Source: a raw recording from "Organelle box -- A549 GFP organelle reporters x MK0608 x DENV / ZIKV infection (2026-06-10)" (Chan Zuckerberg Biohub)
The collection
Live A549 human lung adenocarcinoma cells, each well carrying one GFP organelle marker and one mCherry virus reporter, were filmed uninfected or infected with dengue or Zika virus, with MK-0608 (an inhibitor of viral genome replication) or its solvent DMSO. Nobody chose this recording for what it shows; it may be uneventful.
This movie: well D5, Zika virus plus 30 uM MK-0608. Top left, GFP-TOMM20 (mitochondrial outer membrane); top right, label-free phase, one plane; bottom left, mCherry pAL17, a Zika translocation sensor; bottom right, merge, GFP green and mCherry magenta. From general knowledge, such sensors are anchored in the endoplasmic reticulum and move into the nucleus once cut by the viral protease. Four frames, at 0, 6, 12 and 18 h after the first; filming began a few hours after virus was added, dose not given. Spinning-disk confocal, 0.352 µm per pixel. GFP is a maximum projection that may not span the cells' depth. Gamma is 0.7, bright parts can saturate, and bleaching, drift and focus are uncorrected. Cells can move, divide or detach unseen between frames. Fields of one well may overlap.

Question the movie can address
In infected, MK-0608-treated cells, what do the mitochondria, the sensor's location and the cell layer look like over 18 h, compared with the DMSO and uninfected wells?

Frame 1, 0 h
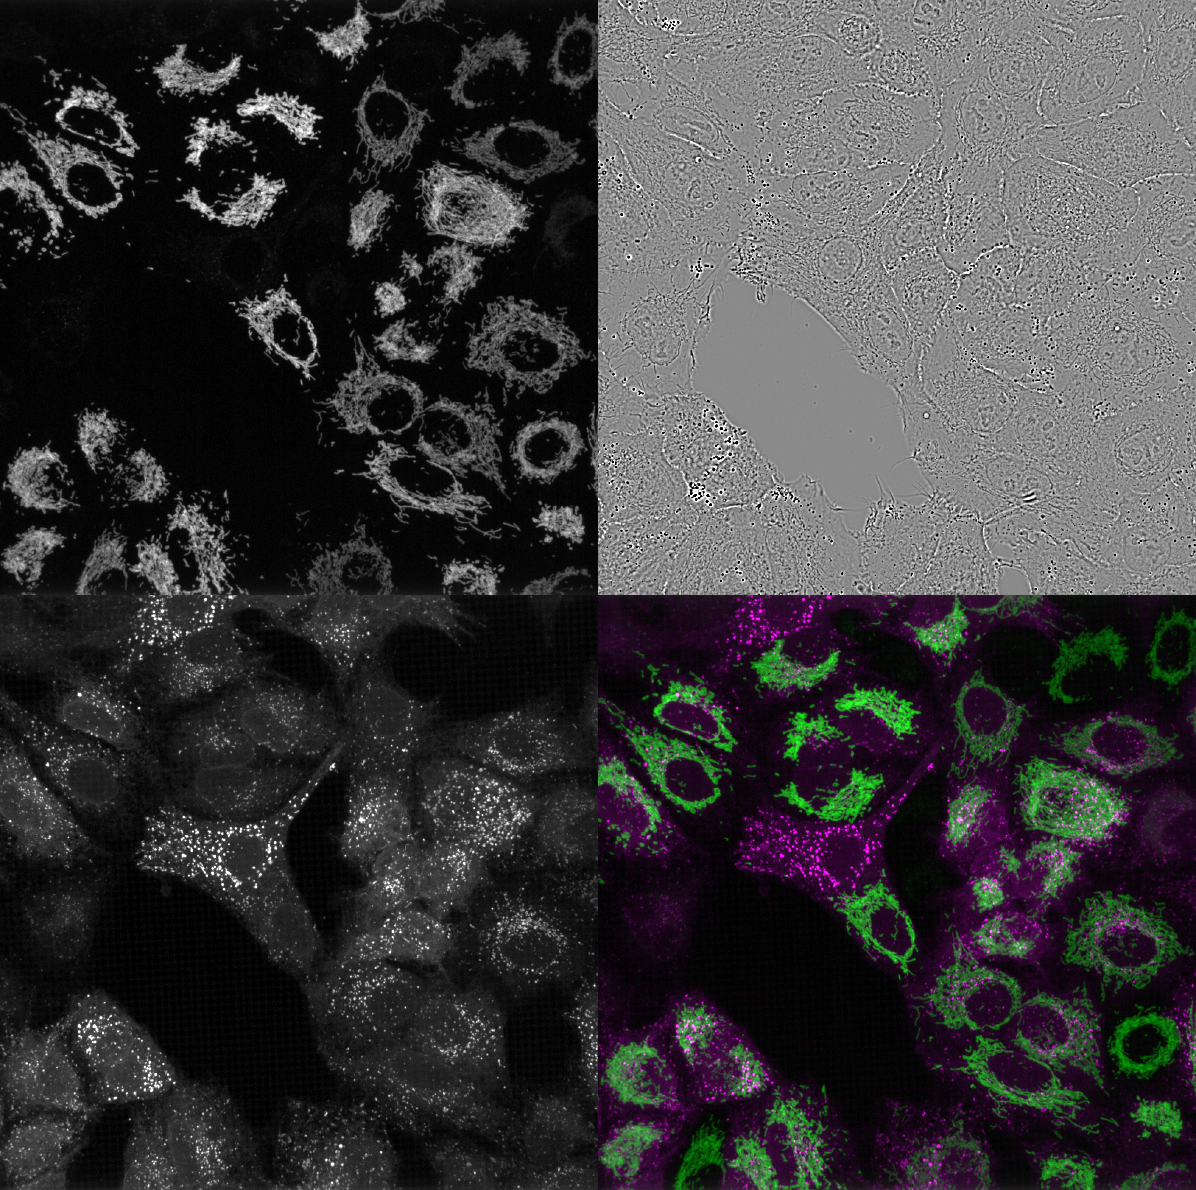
These A549 lung epithelial cells have met Zika virus while MK-0608 is present, a nucleoside analogue that in other work is incorporated by the viral polymerase and halts RNA synthesis. Zika normally translates its genome at the endoplasmic reticulum (ER), where its NS2B-NS3 protease cuts the polyprotein and the genome is copied in remodelled membranes. If the drug works, little protease should accumulate and the ER-anchored sensor should stay mostly uncut and outside the nucleus. The film tests that, and whether mitochondria and the layer stay intact.

At this point the cells look healthy. TOMM20 outlines threadlike mitochondria, ringing the nucleus in some cells and massed on one side in others, with no widespread fragmentation. A few cells have almost no GFP, including the one with the brightest sensor puncta, so expression differs between cells rather than mitochondria being lost. The sensor appears as a dim cytoplasmic haze plus many puncta; no nucleus clearly outshines its cytoplasm, so there is no obvious sign of cleavage. The puncta are probably lysosomes holding degradation-resistant mCherry, or sensor aggregates. Phase shows flat, spread cells in a nearly continuous layer, bordering one large cell-free gap with thin protrusions at its edge. None of this shows which cells the virus entered.

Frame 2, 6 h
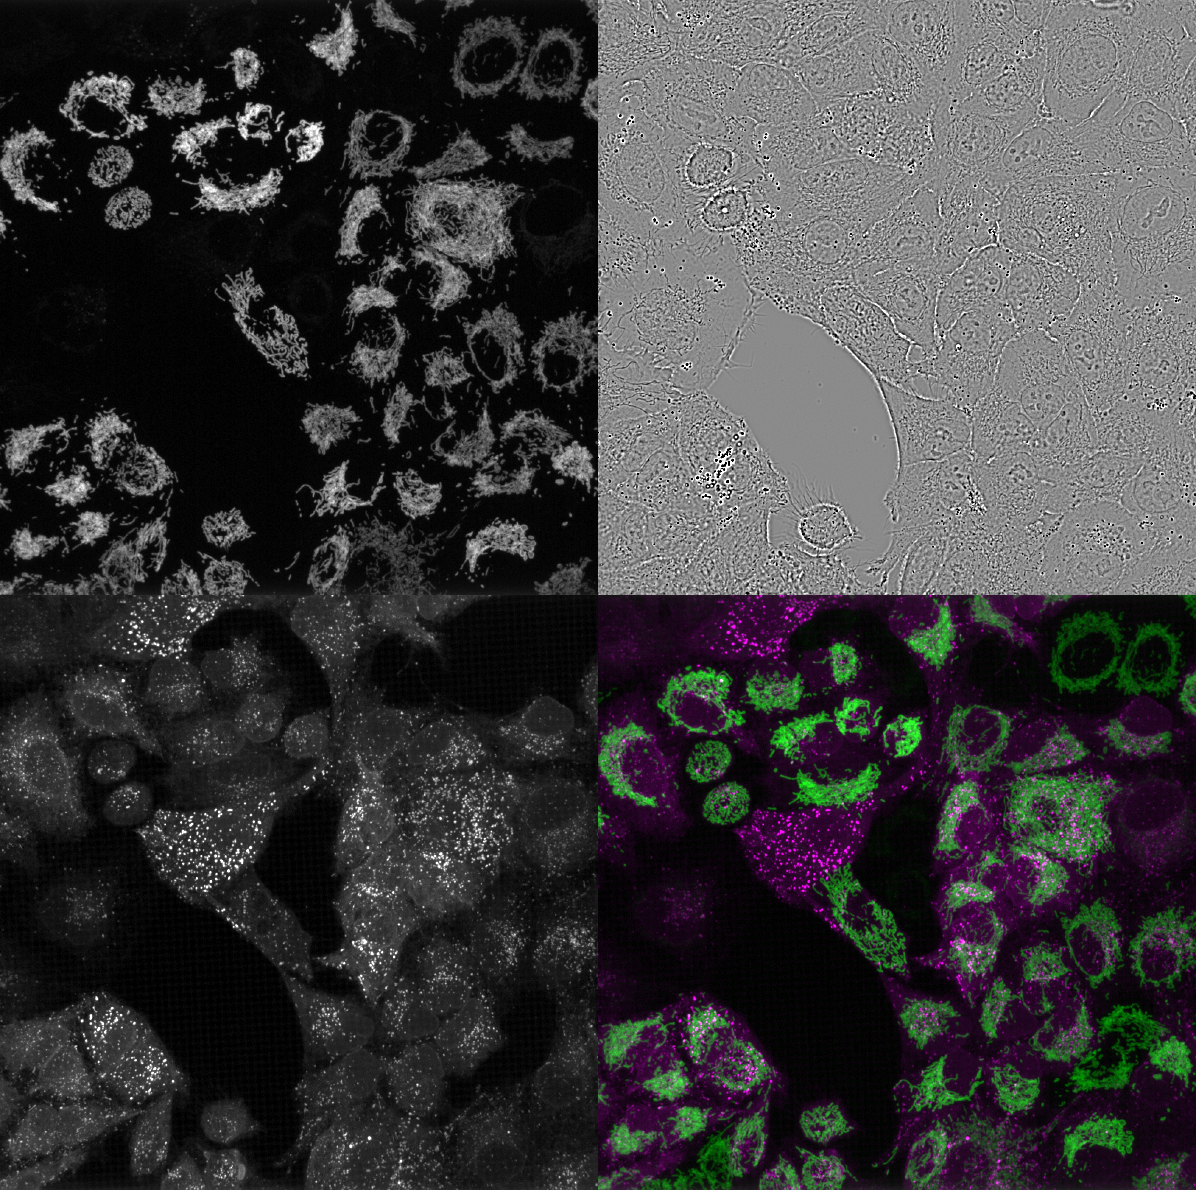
The layer is still growing and moving, so neither the virus nor 30 µM MK-0608 has visibly stopped the cells by 6 h. Two rounded, similar-sized cells now sit side by side within the layer just above the gap, with short mitochondria spread evenly through each. They are probably sisters just finishing division, when mitochondria are normally short and dispersed, so this is not good evidence of viral fragmentation. Another cell has rounded at the gap's lower edge with fine retraction fibres around it; it could be dividing or loosening. The gap has shrunk by roughly a quarter, from about 2,850 to 2,200 µm², as neighbouring cells spread and shifted into it.

Elsewhere TOMM20 still marks threadlike networks, some packed more compactly where cells are crowded. The sensor remains haze and puncta. Many nuclei show as smooth discs, but in spread cells, including one at the upper right, they do not outshine the puncta-rich cytoplasm beside them; small, compact cells look brighter mainly because they are thick. Uninfected wells show the same faint discs, so these are not evidence of cleavage. In one field of the DMSO-treated Zika well a few nuclei already fill with sensor at this time. Low protease activity is therefore plausible here, though uninfected cells or too early a time remain possible.

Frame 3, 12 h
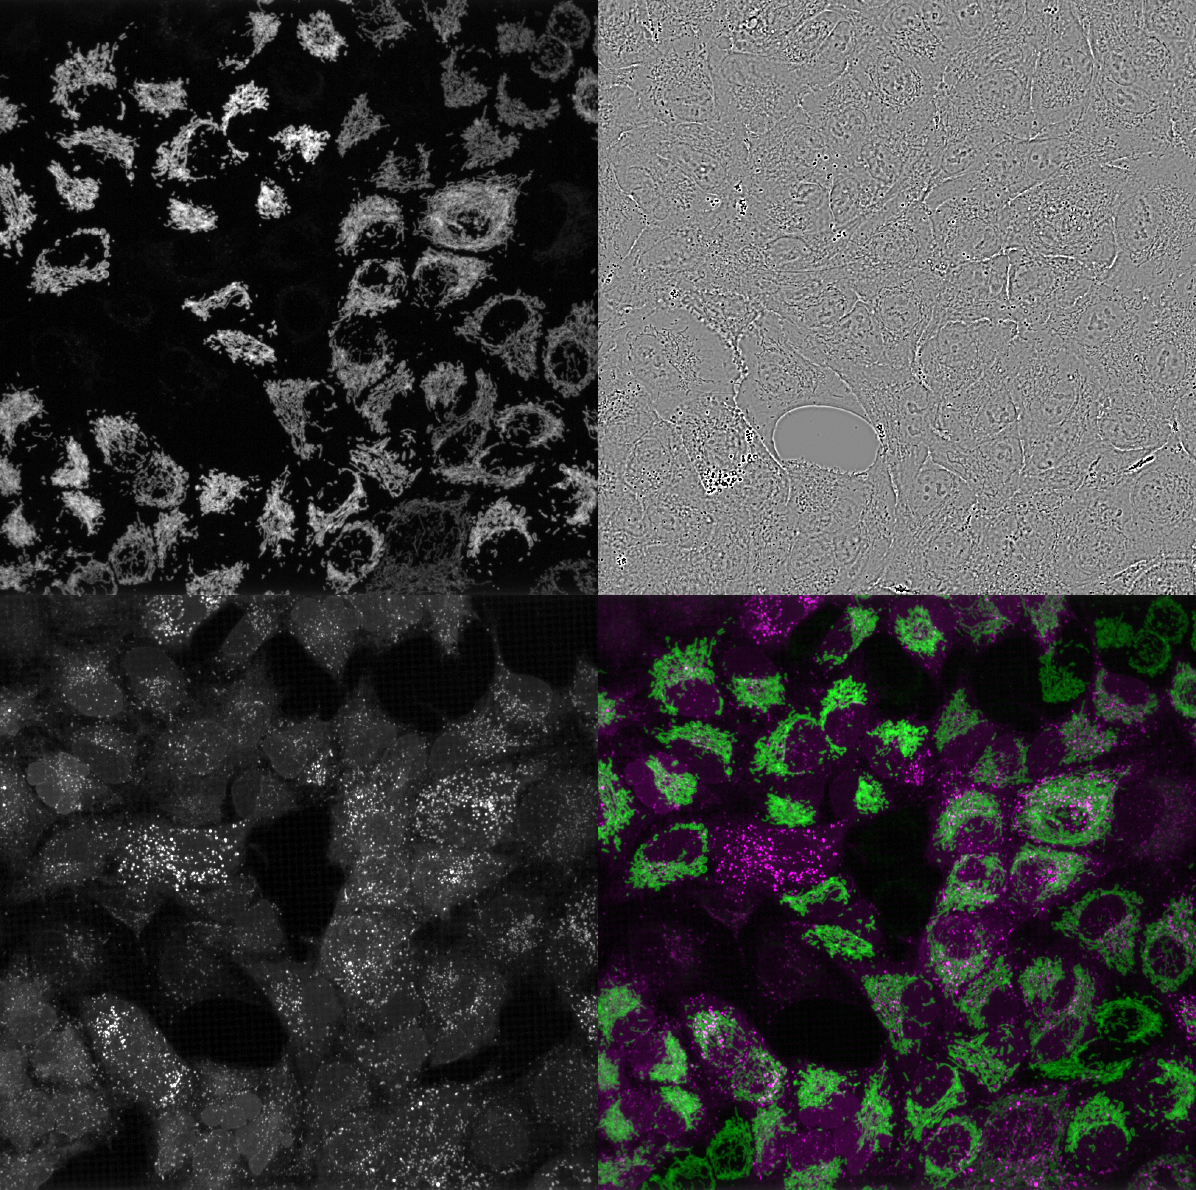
The sensor has begun to enter the nucleus in a few cells. At the upper left a lobed nucleus and a round one are now about twice as bright as the cytoplasm around them, and another lobed nucleus near the gap's lower edge stands out as a smooth, evenly filled shape. This fits a first release of mCherry by viral protease. Most cells still show only haze and puncta, with nuclei no brighter than the faint discs of uninfected wells. In the DMSO-treated Zika well many nuclei are already strongly filled at this time, so cleavage is much weaker in this drug-treated field, as expected if MK-0608 limits genome copying.

The layer has nearly healed its gap: cells have spread in from several sides, leaving a small oval opening of about 360 µm². Its smooth, curved edge would fit an actin cable under tension, as in other epithelia, but actin is unlabelled, and crawling or added cells could also contribute. No rounded cells remain at the earlier sites. The two probable sisters have apparently flattened into the crowd, and the cell at the gap's lower edge has probably respread, perhaps after dividing, which makes loosening less likely.

Most mitochondria still form threads. A few cells, notably one at the left, now carry shorter, thicker, partly ring-like mitochondria; stress, light exposure or local viral effects could explain this, and it is not layer-wide.

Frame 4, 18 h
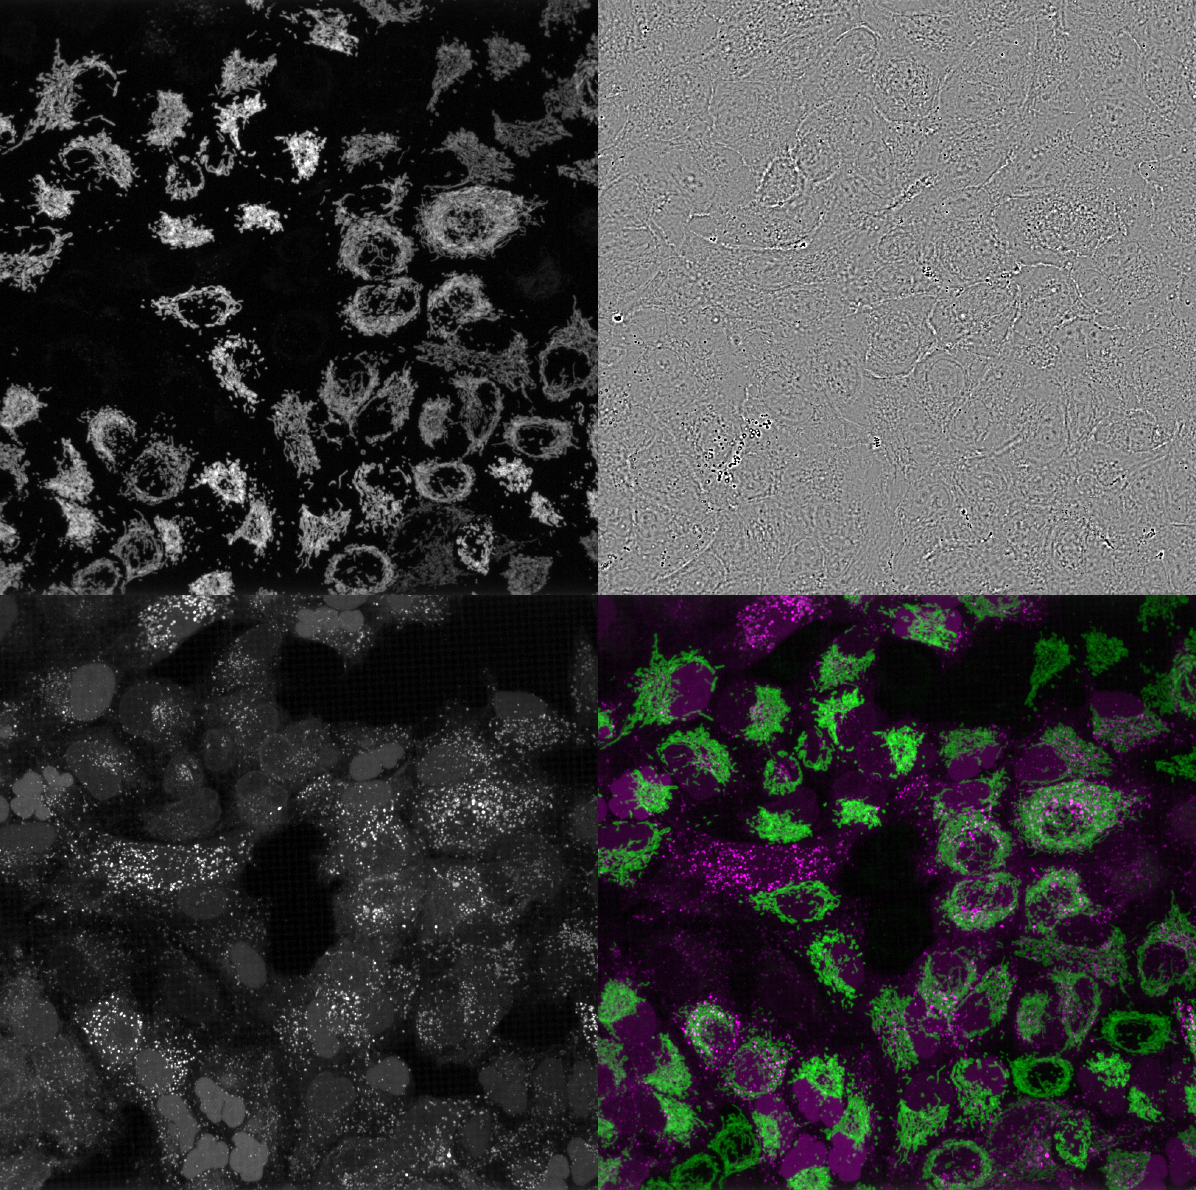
The sensor has now moved clearly into the nucleus in a minority of cells. About a dozen nuclei are bright and two to four times above their surroundings, strongest at the upper left and lower left but also scattered along the top, beside the closed gap and at the lower right. They fill the spaces their mitochondria leave free, while many neighbours keep only haze and puncta. Uninfected wells, with or without the drug, show no such nuclei over the same 18 h, so the change depends on the virus and most likely reports its protease. Zika protein is therefore probably made despite MK-0608, through incomplete inhibition or translation of incoming genomes; in Vero cells, inhibition by this drug was still dose-dependent around such concentrations (PMC4862633). The DMSO-treated Zika well has far more and brighter nuclei, so the drug appears to have reduced or delayed cleavage rather than abolished it.

Several bright nuclei look lobed, with a compact mass of mitochondria nested against the notch. Zika replication vesicles gather on one side of the nucleus in A549 cells in other work (PMC13288479) and could press on it here; similar lobed nuclei appear in the DMSO-treated infected well. Abnormal division or overlapping cells could also explain the shape.

The layer has closed its gap without widespread rounding or loss, whereas rounded, blebbing cells, probably dying, appear in the DMSO-treated Zika well. Most mitochondria here remain threadlike; a few cells hold shorter or ring-shaped ones, not consistently those with bright nuclei.

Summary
Zika translates its proteins at the ER, where its protease could cut the anchored sensor and free mCherry to enter nuclei. MK-0608 should limit genome copying, and so the supply of new protease. At 0 h the sensor was haze and puncta, and most labelled cells held threadlike mitochondria, around or beside the nucleus. By 6 h the layer was spreading into its gap; two rounded cells with short, dispersed mitochondria were probably sisters. At 12 h only a small oval opening remained, and a few nuclei, two of them lobed, had begun to fill, the clearest reaching about twice their surroundings. By 18 h the gap had closed and about a dozen bright nuclei stood two to four times above their surroundings, strongest at the upper and lower left, while others kept mostly haze and puncta. Uninfected wells showed no such filling, so this fits late, uneven protease activity despite the drug. Mitochondria stayed mostly threadlike, with shorter or ring-shaped forms in a few cells, and no widespread cell loss was visible.

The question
Compared with one DMSO-treated Zika well and two uninfected wells, one with and one without the drug, this field lies between them for the sensor and close to uninfected for the rest. Sensor: in two DMSO fields many nuclei were strongly filled by 12 h and 18 h; here and in a second field of the same well only a few were filled at 12 h and a minority at 18 h; uninfected nuclei stayed faint. Mitochondria: mean length of connected TOMM20 pieces fell by about a third over 18 h in both DMSO fields, but changed by less than a tenth in both drug-treated and both uninfected fields. Cell layer: gaps closed here and in uninfected wells, while rounded, blebbing cells appeared at 18 h in the DMSO fields. MK-0608 therefore probably reduced or delayed cleavage and protected mitochondria and cells, without blocking Zika in every cell. Each condition is one well, and fields within a well are not independent, so unequal infection or starting density could contribute. Cells without detectable sensor cannot report cleavage and should not be counted as negative.

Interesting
1. Several sensor-positive nuclei are lobed at 18 h, two already at 12 h, near sites where cells had rounded at 6 h. Strongly lobed nuclei also occur in the DMSO-treated infected well, while they seem rare in the uninfected fields. Viral ER may press on them, or division may have failed. The shape is clear, its cause uncertain. Staining DNA, lamin and viral double-stranded RNA, with uninfected controls, would test this.

2. Mitochondria often nest in the notch of a lobed, bright nucleus. In A549 cells Zika and West Nile replication vesicles cluster on one side of the nucleus, and mitochondria condensed there in West Nile infection (PMC13288479). But one-sided masses also existed at 0 h and are common in uninfected wells, so crowding or polarity may suffice. Confidence is low. Scoring both features per cell, with an NS3 and centrosome stain, would help.

3. A TOMM20-poor cell rich in puncta, and a large cell at the right with dense mitochondria, keep strong puncta without obvious nuclear sensor through 18 h. They may be uninfected. In the DMSO-treated infected well the haze fades as nuclei fill but puncta persist, so puncta probably hold sensor or mCherry that cannot be released. LAMP1 and NS3 staining, plus a protease-resistant sensor, would test this.

